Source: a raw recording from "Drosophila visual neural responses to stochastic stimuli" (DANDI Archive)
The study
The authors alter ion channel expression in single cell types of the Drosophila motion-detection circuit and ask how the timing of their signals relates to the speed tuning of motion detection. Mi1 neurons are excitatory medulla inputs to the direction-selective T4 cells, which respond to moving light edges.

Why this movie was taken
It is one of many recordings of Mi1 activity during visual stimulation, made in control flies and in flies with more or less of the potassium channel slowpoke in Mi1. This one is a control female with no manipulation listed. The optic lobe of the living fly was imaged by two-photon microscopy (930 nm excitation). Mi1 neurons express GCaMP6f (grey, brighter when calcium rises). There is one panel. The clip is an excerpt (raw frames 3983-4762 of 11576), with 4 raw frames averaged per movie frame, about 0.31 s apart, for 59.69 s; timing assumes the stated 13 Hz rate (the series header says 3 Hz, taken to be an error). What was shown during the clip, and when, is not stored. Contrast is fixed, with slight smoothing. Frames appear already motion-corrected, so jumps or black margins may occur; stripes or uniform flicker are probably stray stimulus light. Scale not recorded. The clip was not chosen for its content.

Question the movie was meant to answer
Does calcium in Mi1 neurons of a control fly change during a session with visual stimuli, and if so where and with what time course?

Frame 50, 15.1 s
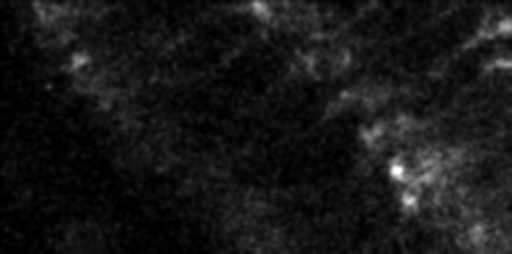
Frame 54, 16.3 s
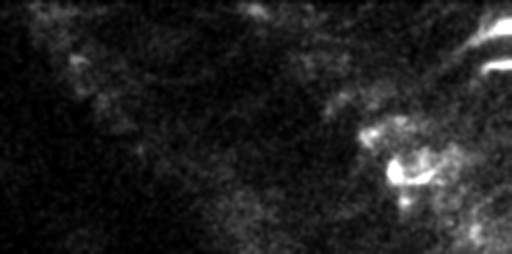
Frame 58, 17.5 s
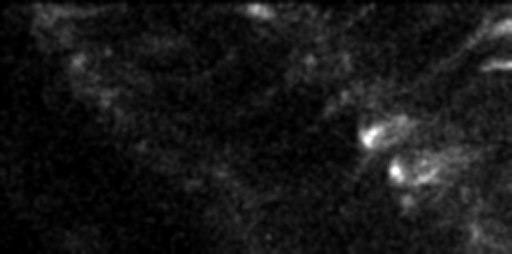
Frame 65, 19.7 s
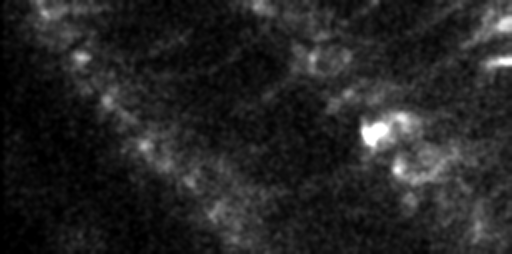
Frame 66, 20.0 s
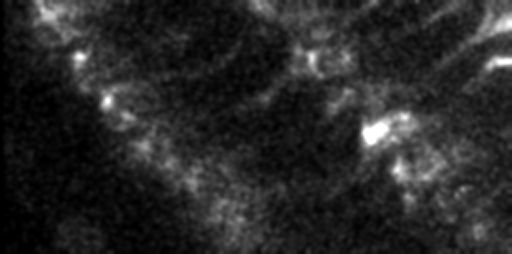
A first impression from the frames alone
Active epochs may replay their fine structure about 30 s later, suggesting three repeated stimulus sequences. The notes report a ten-second recurrence but not a longer one. The epoch at 14.5-20.3 s rises, pauses, passes dominance to the neighbouring arbor, slips near 19.1 s, surges at 19.4-20.0 s and drops at 20.3 s. The epoch at 44.3-49.8 s does much the same: dip at 46.2-46.5 s, neighbour peak near 47.7 s, drop at 48.9 s, rebound at 49.2-49.5 s, fall at 49.8 s. The 25.5-30 s epoch (peak, trough at 28.0 s, rebound at 28.6-28.9 s) also resembles the 54.5-59.7 s one (peak, trough at 57.8 s, rebound at 58.5 s). The 5 s and 35 s epochs match more loosely, both having a brief early dip, a late recovery and shut-off near 10 and 40 s. Adjacent epochs look less alike. Inference: the flicker within epochs may be a reliable Mi1 response to frozen noise shown in rotation, rather than noise or focus drift. Only three pairs exist and the match was made by eye.

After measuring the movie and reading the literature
Flicker follows a shared stimulus; 30-second replay unsupported
The rapid flicker in these fly visual neurons is probably driven by the stimulus, because one of two other flies that could be compared shows nearly the same flicker at the same point of its recording, but one minute of data gives no clear sign that it repeats 30 seconds later as the first reader thought.

Untested first: the full recording and stimulus log were not available, so a 30-s schedule can only be judged from three pairs of epochs.

Mi1 neurons carry signals about brightening into the fly's motion circuit. In this control fly, a cluster of outer-row terminals and fibres switches on about every 10 s, six times in the minute. Within each active epoch the calcium flickers, and the first reader thought the flicker returned three epochs later.

The flicker is real. Halves of the same arbor agree almost perfectly, no frames are duplicated, and residual movement explains little of the fast changes, although it tracks slow brightness. The impression also has a source: the raw trace resembles itself more at 30 s than at 10 or 20 s.

That number mixes the 10-s cycle and epoch size with fine structure. In active epochs, with the mean cycle removed, the proposed pairing ranks tenth of fifteen and adjacent epochs match best; artificially copied epochs are found in nearly every run up to 0.3 log units of added noise. Other versions give ranks of 4 to 12. Whole-cycle and quiet windows are kinder, ranking it 1-5 of 15, but three pairs cannot reach significance.

The best evidence comes from another animal. The clip of rec_15982259, a slowpoke-RNAi fly, starts at the same raw frame, and its flicker matches the main fly's at r = 0.72, far beyond chance, in both halves of the minute. The match follows the nerve-terminal rows and fades in the dark corner, so stray light is a poor explanation. Of four fly pairs with overlapping raw frames, two match clearly, one marginally, and one, main with rec_15982664, not at all. I infer, without a log, that at least the two clearly matching pairs saw the same sequence. The reader was probably right that the flicker is a reliable response rather than noise or focus drift.

If that common drive were replayed every 30 s, one fly should predict the other 30 s away with about 0.76. It does not: correlations there stay within the spread of other lags. Quiet windows do give 0.40 at 30 s, the highest of the offsets but half the matched 0.81.

One loose end remains. After subtracting what the second fly explains, the main fly keeps 0.41 at 30 s. With the 10-s cycle preserved, this ranks first for whole cycles (p = 0.067) but seventh in active epochs, where 10, 20 and 30 s are equal. A spatial component repeating at 30 s is not excluded.

The source paper could not be opened and the record gives no schedule. The nearest paper opened, PMC10256145, used pre-rendered noise for Mi1. Replay is unsupported; a shared sequence would be ordinary design.

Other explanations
1. Three stimulus segments in rotation every 30 s (first reader), about 8%. For: raw autocorrelation; leftover 0.41, p about 0.002 at 30 s and 0.005 for any lag 5-35 s against filtered noise that lacks the 10-s cycle, rank 1/15 in the cycle-preserving whole-cycle test. Leftover survives dropping any one pair (0.34-0.48). Against: active-epoch ranks 10/15 and 7/15 for the leftover; no cross-fly peak at 30 s.

2. Same fine structure in every 10-s block, about 8%. For: leftover active-epoch r is 0.46 at 10, 20 and 30 s alike; all-pair high-pass r 0.16, p = 0.03. Against: plateau only r 0.07, p = 0.16; cross-fly different-epoch r well below same-epoch r. On/off edges can explain the residue.

3. Movement or focus drift, about 4%. For: slow brightness tracks displacement, which could also bias the registration. Against: weak fast correlation; shared with another fly. Focus was not measured directly.

4. Stray screen light, about 5%. For: dark-background r 0.28 between the two flies; main's own background follows its neurons at 0.77, though out-of-focus fluorescence could do this. Against: map follows neuropil, with negative blobs.

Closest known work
Nearest opened: PMC10256145 (passages read). Same: GCaMP6f in Mi1 and one pre-rendered 3-minute Gaussian noise stimulus for receptive fields. Differs: the passages report no cross-fly or 30-s comparison.
PMC13211874 (passages read): Mi1 GCaMP6f with a 500-s ternary noise sequence and filters; no replay analysis in the passages.
PMC8371135 (passages read): ternary noise receptive fields in Tm9.
PMC2628722 (passages read): photoreceptor and LMC voltage to a repeated naturalistic stimulus; nearest for identical repeats, but upstream and electrical.
Left as new: nothing of biological interest. Only the observation that two deposited clips share a flicker at the same raw frame, useful for aligning this dataset.

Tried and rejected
- Raw autocorrelation favours 30 s; not sufficient, because the active-epoch test with a working positive control does not.
- Whole-cycle pairing: 30 s ranks 1/15, but p cannot go below 0.067 and it weakens with jitter. Quiet-phase: ROIs 2-4/15, pixels 3-4/15.
- Filtered-noise null for the leftover: too lenient, replaced by epoch permutation.
- Correction: my first version said 15982859 and 15982956 showed no alignment; a check did not search as far as their 48.6 s offset. Tested now, r = 0.50, p = 0.04, uncorrected.
- The +0.31 s lag is one movie frame; start synchrony is unknown, so no kinetic effect of the RNAi is read into it.
- 15983048 has no raw-frame overlap with any other clip, so it cannot test the shared sequence.

Could processing produce it? Averaging four raw frames and smoothing blur the flicker but act within one file and cannot create a match between two. The excerpt does limit the 30-s test to three pairs, which is how a chance match could look striking. Two-photon plane changes (focus) cannot be separated from activity in one plane.

